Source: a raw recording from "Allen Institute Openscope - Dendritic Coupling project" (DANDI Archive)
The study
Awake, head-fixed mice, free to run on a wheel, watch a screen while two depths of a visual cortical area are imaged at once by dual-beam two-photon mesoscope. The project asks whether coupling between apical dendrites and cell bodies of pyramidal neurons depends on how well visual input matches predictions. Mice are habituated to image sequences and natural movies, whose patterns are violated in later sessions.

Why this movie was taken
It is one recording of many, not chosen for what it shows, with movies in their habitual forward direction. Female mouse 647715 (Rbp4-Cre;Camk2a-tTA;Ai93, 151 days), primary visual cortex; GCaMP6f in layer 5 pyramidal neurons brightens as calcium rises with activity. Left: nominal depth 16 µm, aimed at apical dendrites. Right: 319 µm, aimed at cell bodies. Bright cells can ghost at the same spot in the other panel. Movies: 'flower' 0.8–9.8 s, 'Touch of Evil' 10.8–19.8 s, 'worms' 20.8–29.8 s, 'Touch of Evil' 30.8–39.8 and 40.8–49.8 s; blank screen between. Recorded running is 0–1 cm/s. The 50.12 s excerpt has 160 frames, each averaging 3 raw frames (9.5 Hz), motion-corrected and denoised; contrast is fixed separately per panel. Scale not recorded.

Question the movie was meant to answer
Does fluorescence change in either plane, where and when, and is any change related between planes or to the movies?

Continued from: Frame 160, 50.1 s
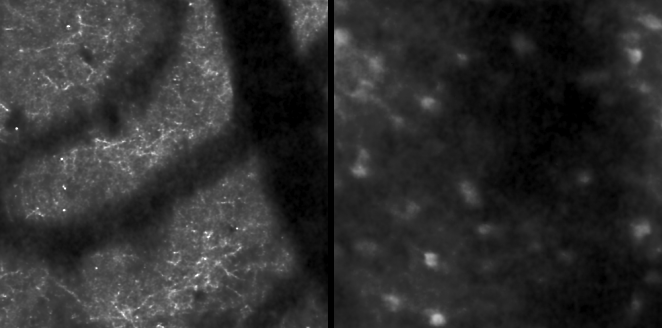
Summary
Layer 5 pyramidal neurons integrate input across two zones: a soma and basal dendrites at depth, and an apical tuft near the surface. From other work, backpropagating spikes carry calcium into the tuft, and dendritic calcium spikes can promote somatic bursts. Here, activity was sparse and passed from cell to cell. During "flower", a lower-edge soma fired by 1.9 s and repeatedly afterwards, while left-edge cells and then members of a touching pair fired separately (4.1–9.8 s). Several somata and a tuft segment rose together about 3 s into "Touch of Evil" (13.9–14.5 s), followed by sparser firing. "Worms" brought a tuft flare in the lower mesh with no somatic match (22.4 s), then the broadest tuft activity of the excerpt (25.8–26.5 s), a lull, and a joint rise of somata and tuft peaking near 29.6 s. In the second "Touch of Evil", small groups fired near onset and again by 33.7–34.0 s. One right-edge soma dominated the start of the third (40.7–41.6 s), and the lower-mesh tuft flared again at 43.2–43.5 s. By 50.1 s most activated cells had returned to near their initial brightness, so their calcium rises were transient.

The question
The movie answers partly. Fluorescence clearly changes in both planes, and some changes are related in time. The best pairing is a segment beside the lower vessel of the central tuft strip and a lower-right soma, which peak together at 14.5 s and again at 25.8 s. A left-strip segment joins the lower-central soma at 6.3–6.6 and 34.4–35.0 s but not at its two weaker flares (11.7 and 40.3 s). That is what weak events fading before the tuft would produce, as about 40% of somatic events do in other V1 layer 5 neurons [PMC6974354]. Many strong somatic events lack a tuft counterpart, some tuft events lack a soma, and no traced trunk links any pair, so coupling is likely for the best pair but unproven. One apparent match, over the lower-edge soma (9.1 s), is probably a ghost.

The relation to the movies is weak. A vessel-side soma rose 0.5–0.7 s and again 3.2–3.4 s after the first two "Touch of Evil" onsets, but was silent in the third. Across the deep cells, activity in the second showing resembled the first and the third more when aligned to movie onset than at any other alignment tried (correlations of only 0.11 and 0.17). The first and third did not match, and no two different movies did. This hints at partial locking in a few cells; "flower" and "worms" each ran once.

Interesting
First, the touching neurons fired about 1.3 s apart (8.5 and 9.8 s), so adjacent layer 5 cells may receive different inputs or belong to different subtypes. I am fairly sure they fired separately, but not why. Many repeats, with retrograde labelling of their targets, would test this.

Second, tuft segments brightened in groups: one lower-mesh group flared at 22.4 s and largely again at 43.2 s without a visible soma, while a wide set lit at 25.8–26.5 s when the deep plane was no busier than elsewhere. In other V1 layer 5 cells only about 3% of tuft transients stay in one branch [PMC6974354], so separate groups are probably different neurons with somata outside the deep plane. Independently active branches of one cell remain possible. I am confident of the local changes but not of their origin. Sparse labelling with a traced trunk, then blocking dendritic NMDA receptors, would separate these.

Third, events varied in duration: the lower-edge soma stayed near saturation for almost 3 s (8.8–11.7 s) and the right-edge soma for about 1 s (40.7–41.6 s), while the lower-central soma's flare at 11.7 s was largely gone within 0.6 s. This could reflect different firing patterns, or different GCaMP6f expression and calcium buffering. I am moderately sure of the difference, since clipping hides peak shape. Unclipped raw traces and simultaneous cell-attached recording would show which.

